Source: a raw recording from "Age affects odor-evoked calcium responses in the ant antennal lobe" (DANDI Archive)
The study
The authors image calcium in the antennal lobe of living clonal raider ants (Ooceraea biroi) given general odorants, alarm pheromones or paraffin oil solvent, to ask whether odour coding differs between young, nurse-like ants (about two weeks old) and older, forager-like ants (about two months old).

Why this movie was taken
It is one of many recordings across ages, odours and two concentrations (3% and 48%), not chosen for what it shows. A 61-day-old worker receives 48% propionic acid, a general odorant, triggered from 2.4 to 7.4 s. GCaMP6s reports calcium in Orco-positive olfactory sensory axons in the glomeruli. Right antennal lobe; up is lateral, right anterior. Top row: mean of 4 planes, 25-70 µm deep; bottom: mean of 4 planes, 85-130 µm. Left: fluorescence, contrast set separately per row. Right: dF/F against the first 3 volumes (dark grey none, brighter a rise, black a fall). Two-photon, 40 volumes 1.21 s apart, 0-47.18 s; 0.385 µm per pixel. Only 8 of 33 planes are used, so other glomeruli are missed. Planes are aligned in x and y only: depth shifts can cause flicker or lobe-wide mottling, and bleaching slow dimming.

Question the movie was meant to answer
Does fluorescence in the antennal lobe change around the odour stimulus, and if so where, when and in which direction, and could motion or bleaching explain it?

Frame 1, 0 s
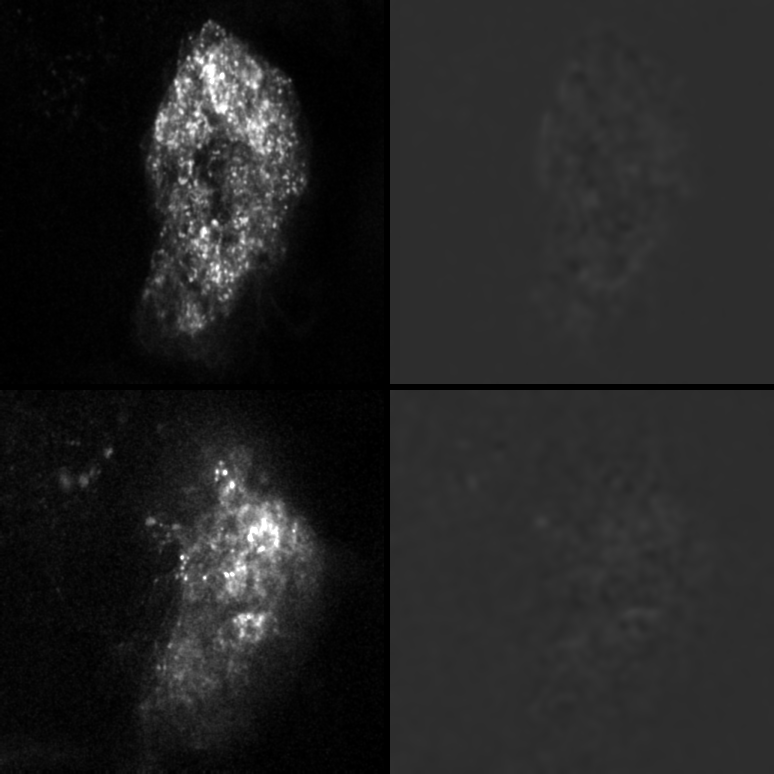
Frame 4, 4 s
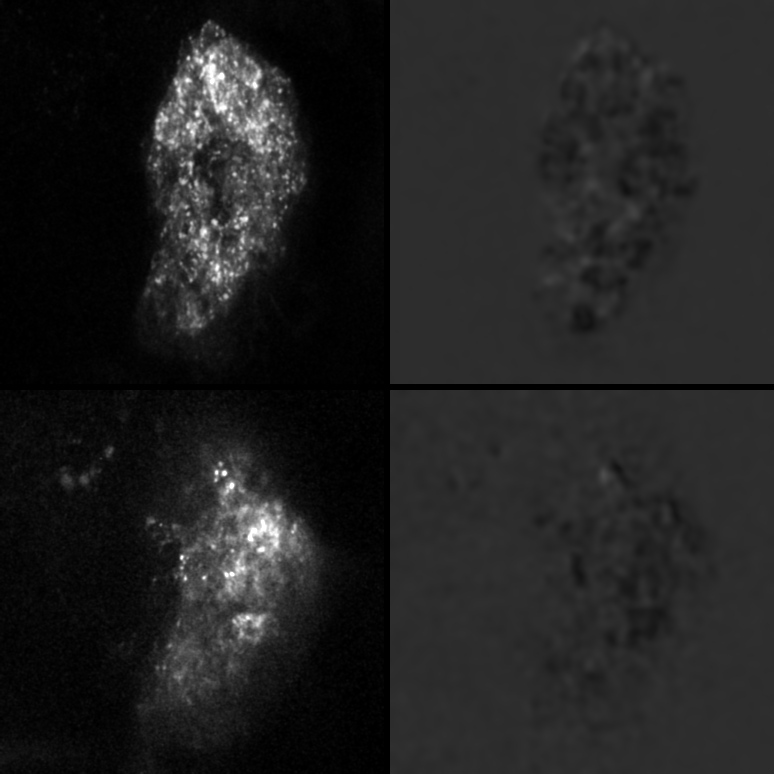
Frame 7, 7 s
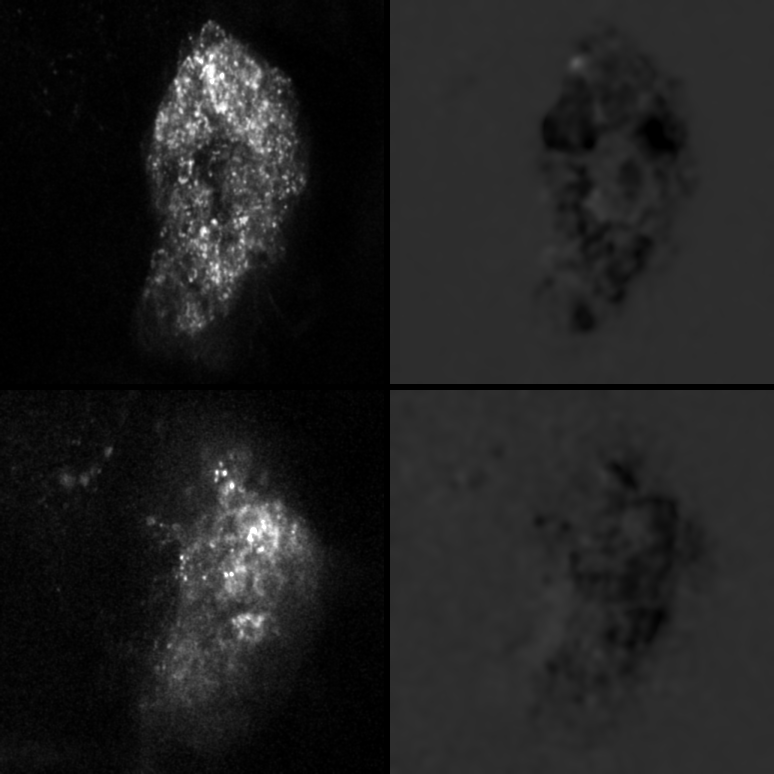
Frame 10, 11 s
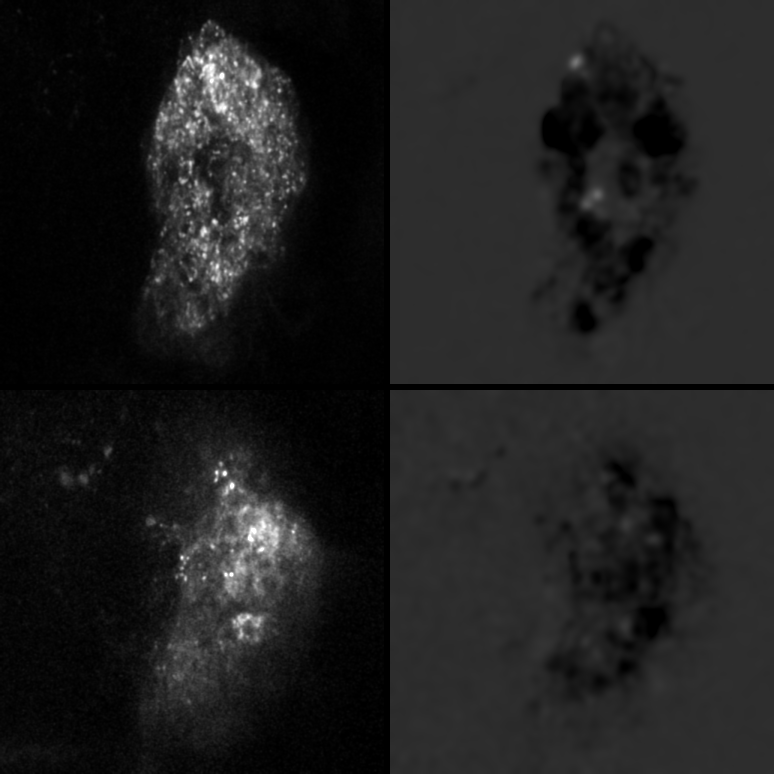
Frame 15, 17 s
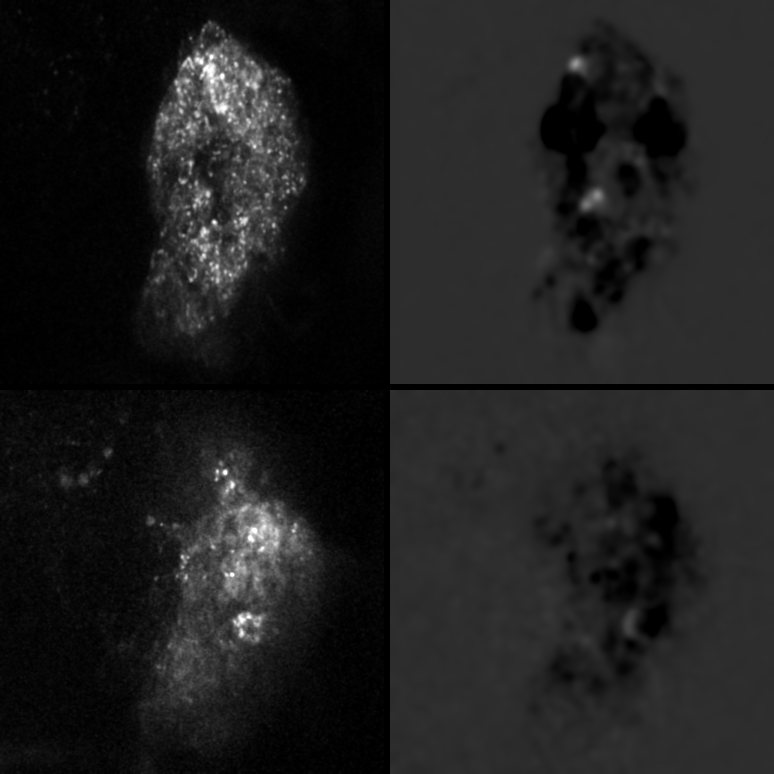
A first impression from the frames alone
Two sharply bounded groups of Orco terminals lose GCaMP6s signal together during the acid, with no glomerulus-wide excitation. Seen: both territories first darken at about 5 s, are solid by 7-8 s while odour is on, and keep nearly fixed borders as they deepen through 13 s; the shallow core between them is largely spared. The notes record the same two falls in a second propionic acid recording of this ant, but only slow, broad dimming with ethanol. Established: in flies, odours can lower basal sensory-neuron firing and glomerular calcium. Inference: these axons carry tonic calcium that the acid reduces, so a general odorant would be represented in Orco axons here by decreases. Alternatives are GABAergic inhibition of terminals, weak-acid lowering of pH dimming GCaMP, and odour-triggered depth movement, which could also repeat.

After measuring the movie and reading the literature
Acid odour dims two patches of smell axons
In two of two trials on one old clonal raider ant, strong propionic acid was followed by two small patches of smell-nerve endings losing roughly a quarter to a third of their calcium-sensor light, while other spots brightened; movement in depth is not ruled out, and clear repeats in other ants are missing.

The question is whether a general odorant can lower, rather than raise, the calcium signal of ant olfactory axons. First, what could not be tested: depth registration with all planes, solvent trials, and a pH or calcium-insensitive reporter. The cause is therefore untested.

The falls themselves are in the pixels. Two lateral shallow territories drop to about -34% and -37% of baseline, against -13% for the rest of the lobe. Because the lobe slides before the stimulus, the relative value matters: with the lobe median removed, both are near zero through frame 4, pass -5% by frame 6 (6 s), and reach -15% and -18% at frame 13. A sliding-baseline check ties the large pair to baselines at frames 1-6.

The first description needs changing. Two small rises start at frames 7-8; other areas also fall; and the territories diverge, the anterior ending above baseline while the posterior stays low.

The pattern appears in 2 of 2 acid trials of this ant and 0 of 1 ethanol trial. Masks carried to the replicate fall more than about 99% of random placements, and the unequal recoveries recur. Across ants given propionic acid it is clear in 1 of 3, faint in 1, absent in 1. One ethylpyrazine movie has a pair of similar area, apparently with motion, and one acid movie has falls long after odour. I make no claim of acid specificity or of generality.

Depth motion is the main rival. Against it, puncta dim in place at frames 8-10, in-plane shifts are tiny, deeper planes do not brighten and the core is spared. For it, the anterior pattern changes at frames 11-16, medial puncta dim nearly as much, and panels average planes 15 µm apart, so a shift could imitate a fall. Bleaching cannot rebound; acidification is less likely but has no control.

I favour a local fall of resting calcium at about 55%. Where it would arise is inference.

The source paper reports very small negative deflections to propionic acid in G2 and G3 of young ants, shrinking with age; these large falls are not described in the parts I read, and maximum projection would tend to hide them. The nearest paper opened reports negative responses to propanoic acid in some fly glomeruli, sometimes with positive off responses. The kind of event is known; what remains is its grouping, duration and unequal recovery in one ant. Decisive next: all 33 planes registered in depth, and every other trial of this ant.

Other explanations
1. Depth motion or deformation, possibly odour-triggered: about 25%. For: x,y alignment only; anterior pattern change; whole-lobe pattern correlation falls to about 0.90 in main and 0.83 in the replicate but stays near 0.97 to f20 with ethanol; similar-area falls in other movies outside acid. Against: puncta dim in place at f8-10; in-plane shifts of 0-1 px; no reciprocal deep rise; core little changed; unequal recovery. Odour-locked motion could repeat in the same ant.
2. Acidification dimming GCaMP: about 10%. For: weak acid, slow and long falls. Against: odour goes to the antennae, some glomeruli rise, 1 of 3 acid ants shows no pair. Untested.
3. Bleaching: under 5% for the local part. Ethanol's lobe slides to 0.675 of baseline without the pair, and the anterior territory recovers past baseline.
4. Source of a true decrease (receptor, neighbours in one sensillum, or presynaptic inhibition): cannot be separated; concurrent rises leave the last two open.
5. After-effect of an earlier trial: trial order unknown, untested.

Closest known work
PMC5960692 (opened, passages): nearest. Drosophila, GCaMP1.3 with Orco-Gal4 in ORN axons: 'Acetic acid (AceA) and propanoic acid (ProA) induced negative responses in some glomeruli during the stimulus, which were sometimes followed by positive off responses'. The passage covers ORN axons and PN dendrites together. Same: compound, sign, later positive phase. Left as new: an ant, a fall lasting tens of seconds, two grouped territories, unequal recovery, at a far higher dose (48% against 1:200).
PMC11265976 (source, opened in part): same species, odorant, indicator; very small deflections in G2/G3. Differs in size, age trend and identified place.
PMC5676773 (opened, passages): inhibitory odours reduce constitutive receptor activity, basal firing and glomerular GCaMP6m signal in fly OSNs. A mechanism, with other odours in the passages read.
PMC6957311 (opened, passages): chloride imaging of inhibition in fly OSN terminals.
PMC6451019 (opening only): inhibition between neurons of one fly sensillum.
PMC13733831 (opening; find gave no match): spontaneous activity in developing ant OSNs.
PMC2841603 (opening only): odour maps in Camponotus.
The source's ref. 18 on 90-day ants was not read: an id recalled from memory, PMC10334690, was not in the collection.

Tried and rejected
Bleaching alone: the anterior recovers past baseline. In-plane drift: re-alignment over +/-3 px finds 0-1 px shifts and leaves the dimming. Reciprocal brightening beneath: none. Repeated frames: no zero frame differences. Random placement in the main movie is circular; only the replicate counts. Puncta test: 4-13 per region, supports in-place dimming at f8-10, ambiguous at f11-15, and not specific to the territories because medial puncta also dim. Sliding-baseline null: none in ethanol; the main pair is tied to early baselines; but late falls occur in rec_16049245 and in the acid replicate (one fall up to 2845 px with start f7, when the rest of the lobe is changing). Projection: each panel averages 4 planes 15 µm apart and is resized and smoothed. Averaging cannot alone create a timed fall, but depth shift within such thinly sampled planes could mimic one, and averaging may merge several glomeruli into one territory. dF/F and contrast: the saturating display exaggerates the sharp borders; the falls survive in recovered fluorescence. Only 8 of 33 planes are seen, so 'largest falls' holds for these planes. A check failed on an import; a check's cut output on deep rises was completed in a check.

